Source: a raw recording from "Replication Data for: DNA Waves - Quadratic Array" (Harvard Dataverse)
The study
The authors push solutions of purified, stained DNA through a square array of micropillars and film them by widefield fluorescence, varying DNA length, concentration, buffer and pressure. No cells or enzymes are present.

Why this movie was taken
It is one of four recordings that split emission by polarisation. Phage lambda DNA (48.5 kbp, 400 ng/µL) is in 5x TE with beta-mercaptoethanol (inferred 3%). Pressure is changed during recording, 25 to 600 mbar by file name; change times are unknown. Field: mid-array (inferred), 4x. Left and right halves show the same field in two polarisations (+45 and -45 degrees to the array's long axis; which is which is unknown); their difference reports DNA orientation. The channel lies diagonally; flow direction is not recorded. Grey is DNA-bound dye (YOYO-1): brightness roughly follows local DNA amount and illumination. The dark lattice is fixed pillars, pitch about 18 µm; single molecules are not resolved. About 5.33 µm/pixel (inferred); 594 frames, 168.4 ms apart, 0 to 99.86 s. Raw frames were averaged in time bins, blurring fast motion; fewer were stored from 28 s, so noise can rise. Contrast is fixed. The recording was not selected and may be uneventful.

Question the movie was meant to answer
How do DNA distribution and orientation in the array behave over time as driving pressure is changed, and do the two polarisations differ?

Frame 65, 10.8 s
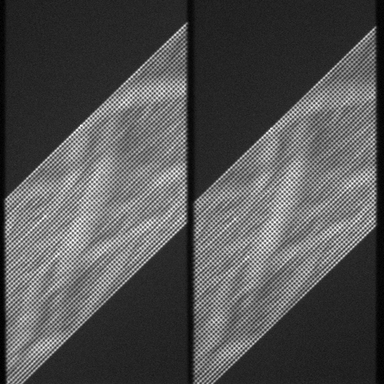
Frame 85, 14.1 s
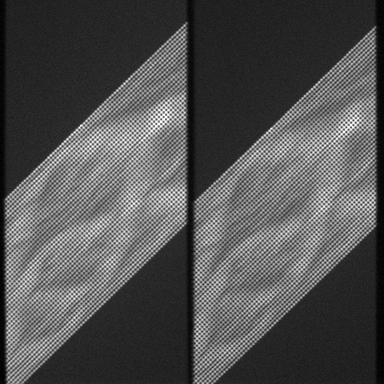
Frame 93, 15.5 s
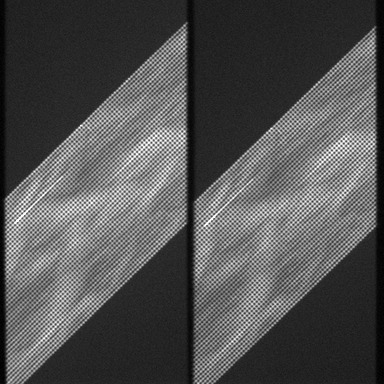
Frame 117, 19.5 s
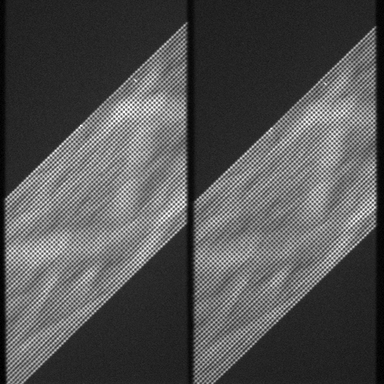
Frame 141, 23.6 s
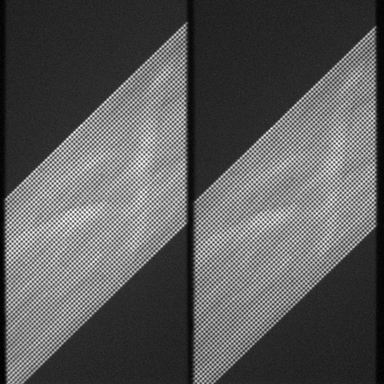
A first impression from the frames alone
Each instability opens with nearly the same band pattern before becoming irregular. Seen: at 10.8 and 40.8 s a flat DNA-rich band meets the upper wall at almost the same place, and a steep band crosses the centre similarly. Earlier notes found the same features at 70.7-70.9 s. Bands appear everywhere with no front, and the likeness fades within about a second. Established: elastic instabilities depend strongly on geometry and stress history. Inference: fixed flaws in the pillars or walls, or the array entrance, set the first pattern, so onset may be deterministic and only later renewal irregular. Three repeats are few.

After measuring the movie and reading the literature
DNA-flow instability reopens with the same two bands
In all three restarts filmed in one device, the same two bright bands of DNA first appear at nearly the same places, and within about half a second to a second the repeats no longer look alike; why those places are chosen is unknown.

The tests that would settle the cause (another device, reversed flow, many steps, a planned defect) cannot be run on these data, and the only other movie is a single ramp that gives no support. What follows is three restarts in one device.

A stained DNA solution in a pillar array goes from calm to unstable flow at 10.10, 40.25 and 70.22 s. In 3 of 3 restarts two bright bands open at nearly the same places half a second later: a steep central band 67, 67 and 68 px from the wall on one transect, and a band meeting the upper wall at 23, 20 and 22 px on another. Whole-field correlations are 0.51, 0.42 and 0.40; only 0, 1 and 0 of 1,936 later frame pairs match them, and none of 1,500 random triplets does. Changing the normalisation or removing rest images does not remove the effect. Averaging within frames blurs moving bands and should reduce, not create, the likeness.

The claim needs narrowing. With strong bands masked, likeness passes its null in only 1 of 3 pairs, bursts 1 and 2. One frame later, burst 3 matches no better than some distant shifts.

Likeness is mostly gone by about one second. Bands drift downstream at about 0.57 mm/s, and following that drift does not preserve it, although part of bursts 2 and 3 stays alike longer and late fluid in bursts 1 and 3 slightly exceeds chance. A speck shows fluid moving at roughly 1.3-2.2 mm/s, so new fluid fills much of the view within about a second. Intrinsic divergence is therefore not separated from differing inflow.

Something fixed probably picks the places, because a uniform straight lattice has no preferred position along its length and the pattern is not mirror-symmetric. That is inference. The first reader's specific cause, flaws in pillars or walls, is not shown: the one clear lattice anomaly does not line up consistently with bright bands. Transport from an entrance about 4 mm away looks too slow at the speed seen, while elastic signals remain possible. Memory of the previous burst is unlikely, since burst 1 followed 10 s of calm.

The nearest paper opened, PMC10893274, describes sustained waves passing without local bias. The comparison of repeated starts was not found in print, but the source paper could not be opened.

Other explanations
1. Fixed pixels, illumination or processing: about 2%. Own calm frame divided or subtracted, rest images regressed out; no likeness before the step; visible in plain frames.
2. Chance: about 5%. 0 of 1,500 triplets, shift null, but only three restarts, and developed frames are autocorrelated.
3. Material carried from the array entrance: about 7% as sole cause. Fastest speck motion seen, about 2.2 mm/s, gives about 1.1 mm in 0.5 s; mid-array is about 4 mm from the entrance if the field is mid-array and the array 8 mm long (sister paper). One speck only, in developed flow; faster fluid and elastic or pressure signals are not excluded.
4. Memory of the previous burst: about 8% as sole cause. Burst 1 followed 10 s of calm and matches; relaxation time 1.43 s (sister paper). Flow before recording is unknown.
5. Steady feed streaks present at every rest: counted within fixed bias. Rest structures correlate 0.38-0.50, partly illumination, but regressing them out does not lower onset likeness.
6. Lattice and channel geometry alone: about 10%. Against: position along the channel is selected, no mirror symmetry. Needs another device.

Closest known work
Nearest: PMC10893274 (passages opened). Same group, quadratic arrays, lambda DNA at 400 ug/mL in 5x TE; device-scale waves pass without local bias, and wave formation is very sensitive to disorder. Same fluid and waves; differs in describing sustained flow, with no comparison of repeated starts in the passages read. Left as new: the same two opening bands in 3 of 3 restarts.

PMC10603618 (passages opened): triangular pillars select wave orientation, circular ones give both with equal probability. Same waves and a designed bias; here any bias is undesigned and brief.

PMC7519150 (passages opened): simulated switched driving of elastic turbulence; different starting states reach the same mean order parameter. Not a spatial pattern.

PMC8537931, PMC9709659 (listings only, not opened): direction-dependent and asymmetric viscoelastic states.

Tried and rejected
First correlation run failed on undefined values. Normalising by the developed mean gave spurious pre-onset likeness (up to 0.89), so it is not used for the headline values. An earlier masked comparison used that subtraction; redone without it and with its own null, it passes in only 1 of 3 pairs. Defect link: one anomaly passed threshold and the shift test had no valid placements. Preferred mirror orientation at k=3: -0.72, -0.42, -0.01, inconsistent, not claimed. The band-following comparison was first described as following material; the speck shows fluid is 2-4 times faster, so that wording is withdrawn. The other movie failed as a replicate.

Averaging and excerpting: each frame averages raw frames over 168 ms, in which bands move about 18 px, so bands are smeared and repeats misaligned by part of a frame; fewer raw frames were stored from 28 s, so burst 1 is less noisy. These should lower likeness rather than create it at matching places. The whole recording was kept, and frames across the three onsets are not copies of each other. Widefield imaging sums over depth, so where a band starts in depth is unknown.

